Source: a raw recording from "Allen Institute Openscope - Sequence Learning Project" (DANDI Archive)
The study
Head-fixed mice on a running wheel passively watch three 2 s greyscale natural movie clips (A, B, C) while two-photon microscopy images four visual cortical areas at two depths each. Random-order sessions precede and follow training in the fixed order A-B-C. The project asks whether cortical neurons come to predict a learned sequence, and whether this is common to several areas.

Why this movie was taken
It is one routine excerpt of many, not chosen for its content. Awake male mouse 686381 (132 days; Cux2-CreERT2;Camk2a-tTA;Ai93) is in a training session, 44 min in, repeats 436-446 of 500, with two earlier training sessions on record. Area PM, 161 µm deep; GCaMP6f in upper-layer excitatory neurons brightens when a cell fires. Left: fluorescence. Right: same field as dF/F against each pixel's median in this clip, 0 to 43%. Flickering speckle is noise. 142 frames over 59.33 s (about 0.42 s each, 4 raw frames averaged, so fast events are blurred); 1.2 µm per pixel; motion-corrected and smoothed. Clips run back to back: A starts at 2.8 s and about every 6 s after; B and C follow at 2 s steps. The mouse runs at about 15-27, 36-48 and 51-59 s, with speed varying, and is otherwise nearly still.

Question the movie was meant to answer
Which cells, if any, change in brightness, when, and does this relate to clip identity, sequence position or running?

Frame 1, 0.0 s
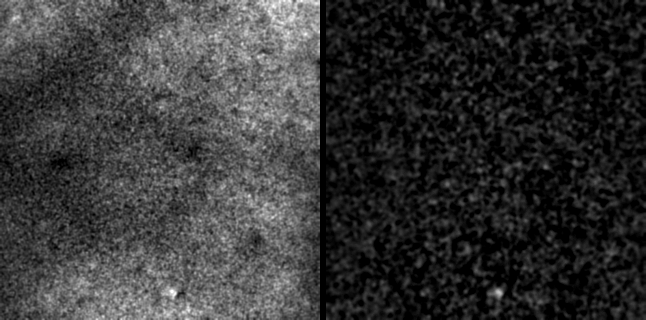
The system is the superficial excitatory network of area PM, a higher visual area, in an awake mouse. Cux2-driven pyramidal neurons carry GCaMP6f: spikes open voltage-gated calcium channels, calcium binds the indicator and fluorescence rises quickly, then decays over a few hundred milliseconds, so each averaged frame reports recent firing rather than single spikes. PM neurons are known from other work to receive input from V1, higher-order thalamus and other cortical areas, and locomotion and arousal can change their gain. After hundreds of A-B-C repeats, a cell could follow clip content, sequence position or running, and the excerpt may help separate these.

At this moment clip B is on screen, by the stated timing, and the mouse is nearly still. The network looks sparsely active: one compact, roughly soma-sized source near the lower edge stands above its own median, so it has probably fired recently. A single frame cannot tie that to clip B. Elsewhere dF/F shows only speckle, including the enlarged region. The diffuse fluorescence is probably mostly neuropil, the mesh of labelled dendrites and axons, with few somata distinct at rest; the broad darker bands may be shadows of overlying vessels. Silent or weakly firing cells could be hidden in this noise.

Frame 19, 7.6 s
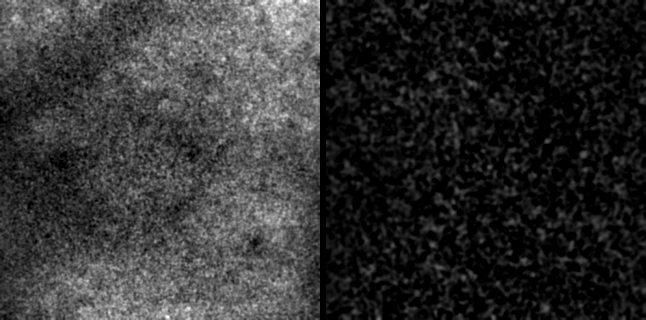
Individual PM neurons fire briefly and at different moments while the mouse stays nearly still, so running cannot explain this turnover. The lower-edge cell has faded by 1.3 s and lights up again at the same place at 6.3 s. By the stated timing, both sightings fall late in clip B, about 1.2 and 1.5 s after its onset, one sequence cycle apart. That fits a response to something in B, or to its position in the sequence; fixed order cannot separate these, and two events could coincide by chance.

Other cells take single turns. A left-side cell glows weakly at 2.1 s, in mid-C, and a cell toward the lower right is bright at 3.8 s, during A. At 5.0 s, just after B begins, a right-of-centre cell and one at the right edge brighten together, so their calcium may reflect firing at the end of A. By 7.6 s, in C, no cell clearly stands out.

Fluorescence also dips across the field by 2.5 s, late in C, recovers abruptly as A starts, dips again late in A and rises early in B. It changes about equally in dark vessel shadows and bright tissue, so display light reaching the detector is more likely than changing neuropil activity.

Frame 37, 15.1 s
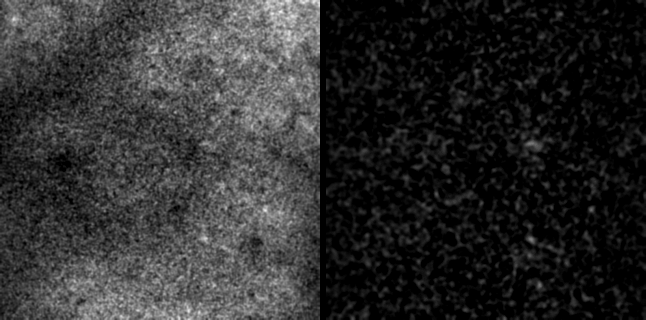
PM neurons keep taking brief turns, and several fall at the same points in the cycle as before, still without running. A lower-right cell fires at 9.7 s, 0.9 s into A, as at 3.8 s, and the right-edge and right-of-centre cells glow at 10.9 s, just into B, as at 5.0 s. The lower-edge cell fires a third time at 12.2 s, 1.4 s into B, together with a soma-sized cell right of centre and a weaker one at lower right. By 12.6 s the lower-edge cell has faded, the right-of-centre cell remains and a weak cell lights diagonally below it; these are gone by 13.9 s, in C, as expected of short bursts seen through a fast indicator. Three sightings at one phase make chance a poorer explanation for the lower-edge cell, though clip and position still cannot be separated.

A different site in the right half brightens faintly at 8.8 s, as A begins, and again at 15.1 s, about 0.3 s into A. That hints at activity around the C-to-A transition, but two weak sightings could be chance. The second also coincides with the start of running, when arousal could raise gain. A thin, process-like streak appears lower down then too, possibly an active dendrite.

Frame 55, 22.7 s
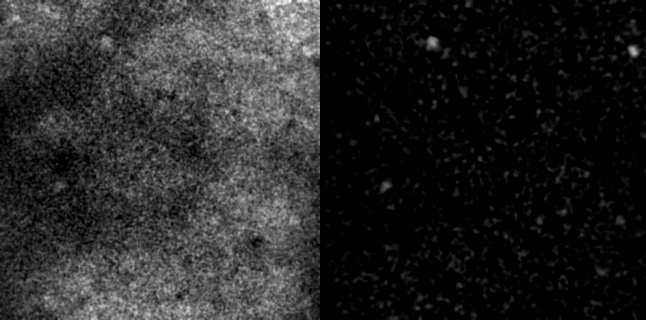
PM fires more strongly and in more cells once the mouse is running, though only after a quiet moment at 16.4 s. The right-edge and right-of-centre cells return around the start of B, at 16.8-17.3 s. An upper-left corner cell and the lower-edge cell light up in mid-B at 17.7 s, others right of centre at 18.9 s as C begins, and several more later in C and A, including the left-side cell. Most fade within about a second. Running probably raises excitability through arousal, while clip or sequence drive decides which cells fire. Local disinhibition is one proposed mechanism in mouse V1, but it is disputed when stimuli are present (PMC5946730), and in other recordings PM activity often falls with running speed (PMC8967903). Individual cells stand out at 21.5 s although the surrounding signal is low, which argues against a field-wide brightness change.

The A-associated site right of centre returns at 21.0 s, 0.2 s into A and far brighter, now as a soma-sized cell. A second cell below it peaks at 21.5 s, where the earlier streak had its brighter end, so that spot was probably a soma. This strengthens an A-linked reading. By contrast, an upper-left cell is active from C into late A, at 22.7 s, so it is not confined to one clip.

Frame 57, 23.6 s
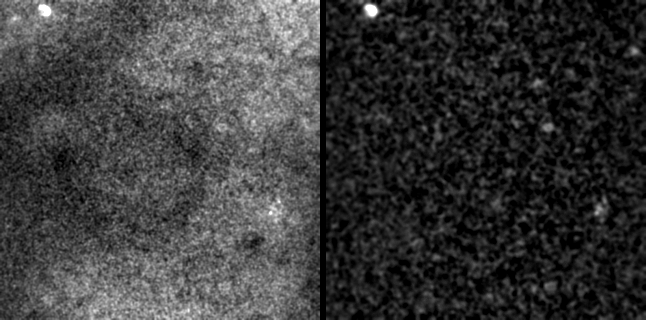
As clip A gives way to B, with the mouse still running, activity passes rapidly from one set of PM cells to another. The upper-left cell seen in late A is gone by 23.1 s, about 0.3 s into B, while a cell at the right edge, already active in late A, peaks and a cell right of centre brightens abruptly. Both have faded strongly by 23.6 s, as expected of short spike bursts whose calcium is quickly cleared. Meanwhile a different cell in the upper-left corner climbs from faint to the brightest in the field, and a weaker, patchy source emerges at lower right.

Running alone would not readily explain such staggered timing; more likely it raises gain while changing visual input selects cells. The edge and right-of-centre positions also lit around each earlier A-to-B switch, three of them wholly or largely without sustained running, which makes spontaneous firing unlikely; B content, late-A content or sequence position could drive them. The surrounding signal rises early in B, as in every cycle so far and equally in vessel shadows and bright tissue, so it is probably display light and not neuropil. Opposite changes among cells argue against movement as the whole cause.

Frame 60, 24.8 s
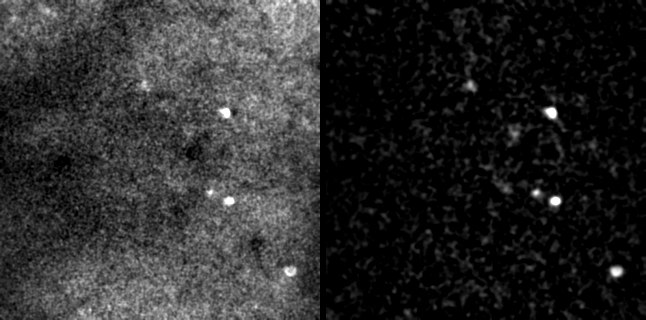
PM cells fire in a staggered relay through the second half of B while the mouse keeps running. The upper-left corner cell stays active to 24.0 s, then fades and is gone by 24.8 s. The lower-edge cell flares at 24.0 s, about 1.2 s into B, and has cleared by 24.8 s. The same place has now lit in mid-to-late B in all five cycles, a strong link to that moment.

A cell right of centre climbs from faint to bright and stays bright at 24.8 s, suggesting sustained firing; it was also active late in B at 18.5 s. A lower-right cell, ring-like as expected when GCaMP6f is kept out of the nucleus, peaks at 24.4 s. Near the B-to-C switch, an upper cell right of centre lights abruptly, as at 18.9 s; a faint streak below it may be its dendrite. A smaller source also appears.

The surrounding signal falls meanwhile, as it does late in each B, so a general running-related rise cannot explain these bursts. Changing clip content probably recruits different cells, but learned position remains possible.

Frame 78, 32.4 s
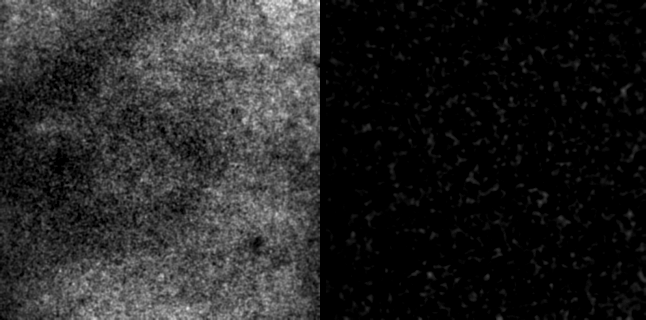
PM firing thins out as running ends at about 27 s, consistent with falling arousal-linked gain, yet clip-timed responses continue. At 25.2 s, 0.4 s into C, an upper cell nearer the middle of the field is intensely bright, as at 19.4 s. By 26.1 s the bright group has faded, and the left-side cell is intensely active with a weaker one at the right. At 27.8 s, 1.0 s into A, a source beside the former ring-like cell lights with the cell below the A-linked site, but the A-linked cell itself stays dark, so its response can fail.

With the mouse nearly still, responses are fewer and mostly weaker but recognisable. The right-edge and right-of-centre cells glow at 29.0 s, 0.2 s into B; the ring-like cell's site is bright at 30.3 s and the late-B right-of-centre cell follows by 30.7 s; the upper cell of the B-to-C switch reappears faintly at 31.1 s. Visual drive or sequence position probably times these cells while behavioural state scales them. The corner and lower-edge cells are exceptions, with no clear firing in mid-B around 29.9 s. A field-wide dip at 28.6 s matches the dimming late in each earlier A, so display light explains it better than neuropil quieting; no cell is active at 32.4 s.

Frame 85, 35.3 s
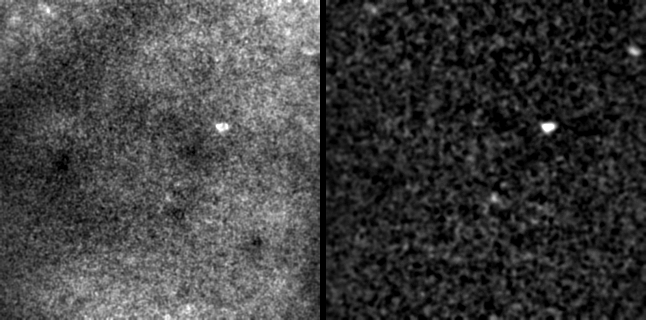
PM is sparsely active but follows the clip cycle again while the mouse is still nearly still, so running is not needed for strong firing. A lower-right cell emerges at 33.2 s, peaks at 33.7 s, 0.9 s into A, and is gone by 34.5 s. The same place lit about 1 s into A at 3.8, 9.7 and 27.8 s, also without sustained running. The A-linked right-of-centre cell and the one below it stay dark this time, so cells timed to the same clip differ in how state affects them.

Around the A-to-B switch, the right-of-centre and right-edge cells light up between 34.5 and 34.9 s. The first stays bright into B while the edge cell weakens, and a faint upper-left source appears at 35.3 s. The pair has now fired around this switch in every cycle, so its timing is well supported. At only about 0.1 s into B, spikes may follow late-A content, B's onset or expectation of B; frame averaging blurs these.

The surrounding signal rises by 35.3 s, early in B as in earlier cycles, so growing arousal before the coming run is not needed to explain it.

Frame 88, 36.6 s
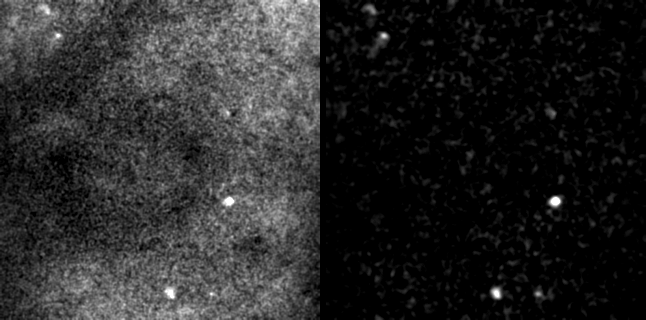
PM cells replay, in roughly the same order, the relay seen through clip B two cycles ago. The right-of-centre cell and the right-edge cell collapse within one frame, so their spiking has probably stopped. The upper-left corner cell and the lower-edge cell are bright by 35.8 s, about 1 s into B. The lower-edge cell peaks at 36.2 s as another cell, lower and right of centre, emerges and strengthens by 36.6 s, late in B.

Recurrence at the same places 12 s apart makes chance unlikely and strengthens the lower-edge cell's link to mid-to-late B, although it failed in the previous cycle, just after the first run. Firing begins before running at about 36 s, so locomotion did not trigger it; clip content or learned position could. At 36.6 s another upper-left cell lights, with a faint trailing signal, possibly a dendrite.

The surrounding signal falls late in B as running starts, just as it falls late in every earlier B and equally in vessel shadows and tissue. This fits changing display light better than neuropil or a running effect.

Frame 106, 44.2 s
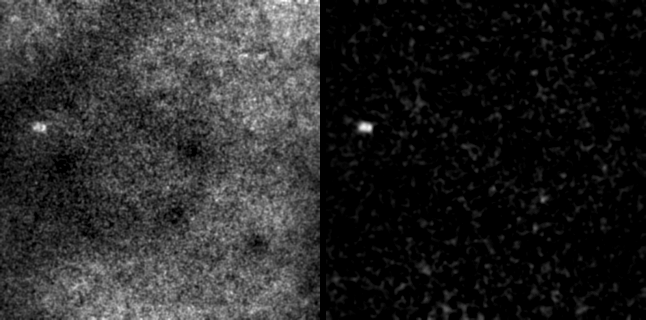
Different PM cells fire at matching points in successive cycles, further evidence for stimulus-locked activity. The mouse runs throughout, so running alone cannot set this order. The left-side cell fires in mid-C from 37.9 s and again in the same place at 43.8-44.2 s; it also fired in C at 20.6 and 26.1 s. It was strong in each of these cycles with running but weak at 2.1 s and not clear at 32.4 s, when the mouse was nearly still, so running may boost a C-linked drive.

Early in A, the A-linked right-of-centre cell returns strongly at 39.1 s, and the cell below it peaks by 39.6 s. The right-edge cell lights as B begins, at 40.8-41.2 s, with its right-of-centre partner only faint. The upper-left corner cell is active at 41.7 s, 0.9 s into B, and the lower-edge cell is bright with it by 42.1 s, renewing their mid-to-late-B timing. At 42.9 s, as B gives way to C, two right-of-centre cells are bright where one was strong and the other faint at 36.6 s; both are gone by 44.2 s.

Recurrent clip features probably recruit these cells; learned position remains inseparable here.

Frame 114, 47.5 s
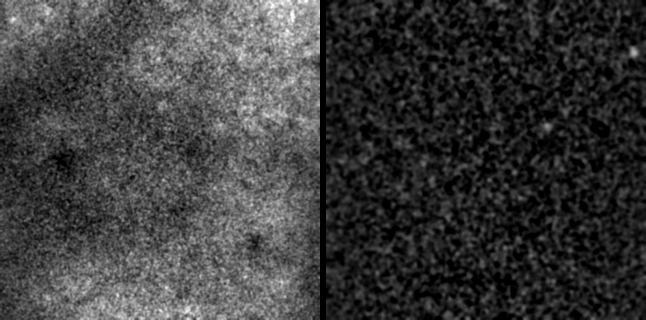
The PM network repeats its A-to-B pattern while the mouse still runs. The C-linked left cell fades at 44.6 s and is gone by 45.4 s. The A-linked right-of-centre cell peaks at 45.0 s, 0.2 s into A, and the one below it is brighter at 45.4 s as the first fades. The same pair peaked in the same order at 21.0 and 21.5 s, and at 39.1 and 39.6 s, so the A-linked reading gains support. A lower-right cell peaks at 45.9 s, 1.1 s into A, close to the timing at 3.8 and 33.7 s.

After a lull at 46.3 s, the right-edge cell is already bright at 46.7 s, about 0.1 s before B; the right-of-centre cell joins at 47.1 s, and both fade strongly by 47.5 s. This switch has drawn the edge cell in every cycle. Late-A features could drive its early start, and expectation of B remains possible, though frame averaging limits the timing.

The surrounding signal rises early in B by a similar amount in running and still cycles, and equally in vessel shadows and bright tissue. That favours light from the display over neuropil or focus shift.

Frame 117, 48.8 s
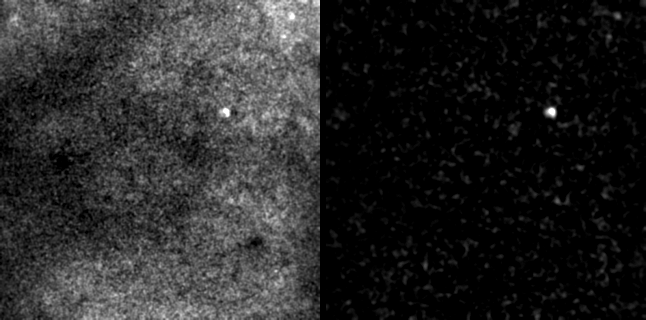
PM largely skips its mid-B relay this cycle, then one cell fires strongly at the B-to-C switch. The right-edge and right-of-centre cells have faded by 48.0 s. The upper-left corner cell is at most faint then, 1.2 s into B, the lower-edge cell does not clearly appear, and the late-B right-of-centre cell stays nearly dark, so these B-linked responses vary in strength or fail. The corner and lower-edge cells also failed around 30 s, just after the previous run, and running stops around now. Falling gain is therefore plausible, although both fired before running at about 35.8 s, so locomotion itself is not required.

By 48.8 s an upper cell right of centre goes from undetectable to intensely bright within one frame, as expected of a spike burst. The same place lit near this switch at 18.9, 24.8, 31.1, 37.0 and 42.9 s, so its timing persists across running and stillness. Late-B content, C's onset or expectation of C could drive it.

The surrounding signal falls through late B again, as in every cycle under differing locomotion, so display light remains its likely source.

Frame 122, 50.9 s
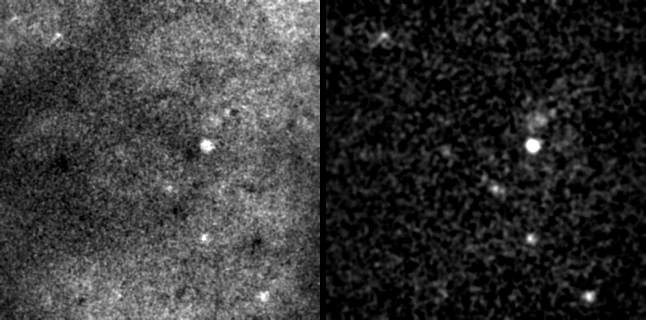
PM keeps its C-linked timing without sustained locomotion, then several cells fire together as C gives way to A and running begins. The cell that burst at the B-to-C switch is still bright at 49.2 s and almost gone by 49.7 s. The left-side cell then lights at 50.1 s, 1.3 s into C, weakens at 50.5 s and is gone by 50.9 s. The same place lit 1.1-1.4 s into C at 26.1, 37.9 and 44.2 s, so recurrent C content, or its learned position, probably times this cell. It fires here while the mouse is nearly still, so running is not required, but more weakly than in those running cycles, which leaves a running boost likely.

At 50.9 s, about 0.1 s into A, a right-of-centre cell jumps to intense brightness, with weaker cells below it, at lower right and upper left. The lower-right one also lit around the C-to-A switch at 26.9, 38.7 and 45.0 s. A diffuse patch above the bright cell may be active neuropil or an out-of-focus cell. Late-C content, A's onset, expectation of A or rising arousal could recruit them. The raised surroundings match the brief rise at other A onsets, probably display light, which cannot explain one cell's burst.

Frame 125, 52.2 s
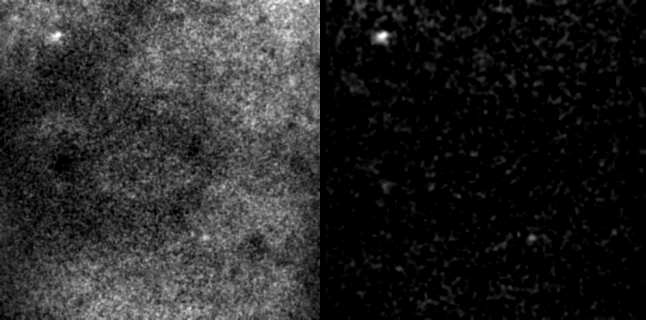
PM hands activity from one group of cells to another through the first 1.4 s of A, while running gets under way. The right-of-centre cell stays intense at 51.3 s, drops to a faint trace by 51.8 s and is then gone, so its spiking probably stopped around 51.3 s. The cell below it strengthens to 51.8 s, about 1 s into A, then almost vanishes. The same pair fired early in A in the same order at 21.0-21.5, 39.1-39.6 and 45.0-45.4 s, so both their timing and their sequence are supported. An upper-left cell climbs more slowly, peaks near 51.8 s and persists, weaker, at 52.2 s.

The lower-right cell of the C-to-A switch fades early, and its neighbour that fired about 1 s into A at 3.8, 33.7 and 45.9 s does not clearly fire, so that response can fail.

Surrounding signal falls as running continues, so a sustained running-related rise does not explain the burst. A's content probably selects these cells; learned position remains possible.

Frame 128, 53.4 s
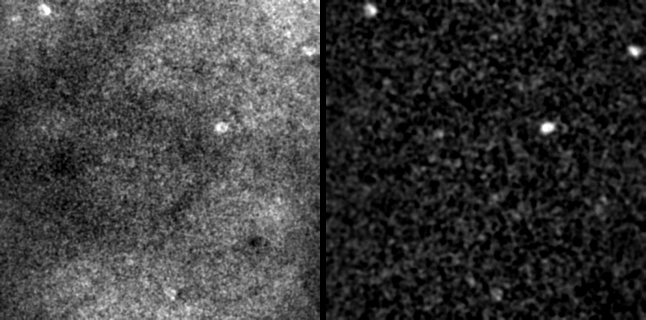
PM repeats its A-to-B handover while the mouse runs, and the relay into B that largely failed last cycle is under way again. The late-A upper-left cell is almost dark by 52.6 s, when the right-edge and right-of-centre cells first glow faintly. Both are bright by 53.0 s, 0.2 s into B; by 53.4 s the edge cell weakens slightly while the other strengthens, so they are not simply rising and falling together. The edge cell has fired around this switch in every cycle, its partner usually with it. The faint start around B's onset makes late-A content or expectation of B plausible, but frame averaging cannot settle that.

The upper-left corner cell climbs from faint to bright by 53.4 s, 0.6 s into B, with a weak lower-edge source. Their near-absence at 48.0 s therefore reflects variable responses rather than lasting loss.

Surrounding signal rises early in B again, by about the same amount in vessel shadows and bright tissue, as expected of display light rather than neuropil.

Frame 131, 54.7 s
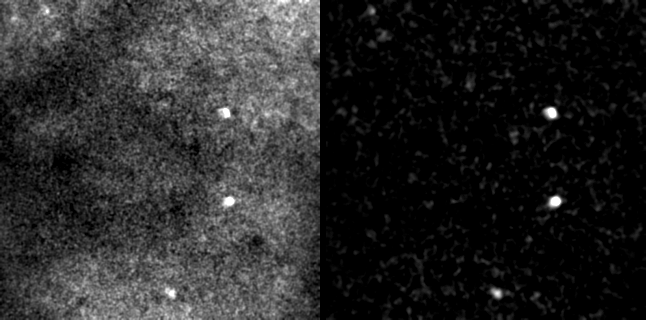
PM completes its mid-to-late-B relay while the mouse runs. The right-edge and right-of-centre cells go dark within one frame, by 53.9 s, so their spiking has probably stopped. The upper-left corner cell keeps firing to 54.3 s and is faint by 54.7 s, while the lower-edge cell flares at 53.9 s, peaks at 54.3 s (1.5 s into B) and then fades. Both matches to earlier cycles strengthen their B-linked timing.

At 54.3 s two other right-of-centre cells fire. The lower one appears abruptly and stays intense; the upper one, a close neighbour of the cell just silenced, strengthens to 54.7 s. The same places lit near this switch at 18.5-18.9, 24.4-24.8 and 42.5-42.9 s. Because the upper cell now starts about 0.5 s before C, C's onset, which I had listed as a possible driver, looks unlikely to start this response; late-B content or expectation of C remains.

The surrounding signal falls late in B again, as in every cycle, consistent with display light.

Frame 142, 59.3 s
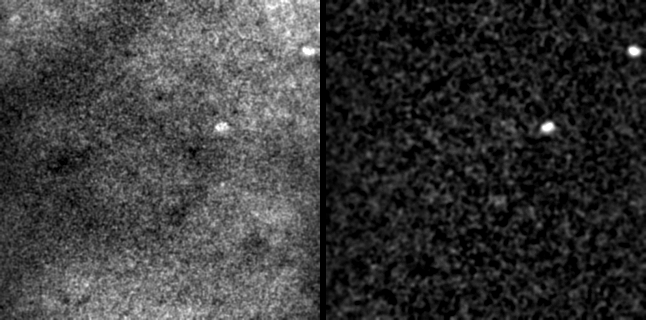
PM closes the excerpt with another full C-to-A-to-B handover while the mouse runs. The late-B pair is silent by 55.5 s, after an upper cell near the middle of the field fires at 55.1 s, early in C, and the left-side cell fires weakly late in C, to 56.4 s. At 56.8 s, at A's onset, a lower-right cell lights, and so, outside its usual B timing, does the lower-edge site. By 57.2 s, 0.4 s into A, the right-of-centre cell is intense, with the cell below it and an upper-left cell also active. It fades strongly by 57.6 s, while the upper-left cell persists and lower-right activity passes to a neighbour about 35 µm away. By 58.5 s the network is nearly silent, with a faint trace at the right edge; that cell and its right-of-centre partner are bright by 58.9 s, about 0.1 s into B, and remain so at 59.3 s.

Surrounding signal rises early in C, briefly around A's onset and early in B, with the same course in every cycle whether or not the mouse runs. Its equal size in vessel shadows and tissue points to display light rather than neuropil.

Recurrent, variable timing across running and stillness favours stimulus-locked drive; fixed order still cannot separate clip identity from learned position.

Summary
Upper-layer excitatory neurons in PM fire sparsely against a diffuse glow, probably neuropil. Bursts raise calcium, GCaMP6f brightens, and most cells fade within about a second. The network passes activity among small groups in an order that repeats every 6 s. Around A-to-B, a right-edge cell fires in all ten cycles, usually with a right-of-centre partner. A lower-edge cell follows in mid-to-late B (eight of ten), with an upper-left corner cell (clear in five). One right-of-centre cell fires late in B and an upper one around B-to-C, a left-side cell later in C (clear at 20.6, 26.1, 38.3, 44.2, 50.1 and 56.4 s), and a lower-right cell as C ends (nine of ten). Early in A, another right-of-centre cell fires, then one below it (21.0-21.5, 39.1-39.6, 45.0-45.4, 51.3-51.8, 57.2 s). Summed activity of the main cells is about twice as high in running as in still periods. Recurring visual input probably times the bursts, while behavioural state sets the strength of many.

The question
Largely answered for the clearest cells. They brighten at repeatable moments, from the first still cycles onward, so running is not required for the timing. Running goes with stronger firing in most, but there are only three bouts, and elsewhere PM activity often falls with speed (PMC8967903). Clip identity and sequence position cannot be separated here, because order never changed. A random-order recording from this mouse two weeks earlier, before training, shows what appears to be the same field and helps: at matching positions, the early-A cell fired on ten of ten scored A clips, the lower-edge cell on seven of seven B clips and the left-side and end-of-C cells on seven of seven C clips, whatever came before or after. Clip content is therefore enough to drive them, and no learned order is needed. Identity across days rests on position, and the depths differ by 14 µm.

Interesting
1. State changes response strength differently across cells. The early-A right-of-centre cell fires clearly only in the five cycles within running bouts, the right-edge cell fires in all but about half as strongly when still, and the lower-right mid-A cell is, if anything, brighter when still. The corner and lower-edge cells both fail around 30 and 48 s, just after runs. In V1, movie responses likewise keep their timing while their gain varies, there across weeks (PMC8397750). Cause unknown. Test: score every repeat against pupil size and speed, with eye tracking.

2. The A-to-B pair may hold a trace of learning. The edge cell already glows 0.1-0.3 s before B in several cycles, and its partner fires mostly within 0.6 s of B's onset here but about 0.3-1.0 s after it in the random-order recording, while the lower-edge and late-B cells keep their timing. Confidence is low: frames blur 0.4 s and the match could be wrong. Test: full-rate traces of tracked cells, with B omitted or replaced after A.

3. The field-wide rise and fall is probably not neuropil. It repeats every cycle, ignores running, and is equally large in vessel shadows and bright tissue, as display light reaching the detector would be. Confidence is moderate. Test: play the clips with the laser blocked.

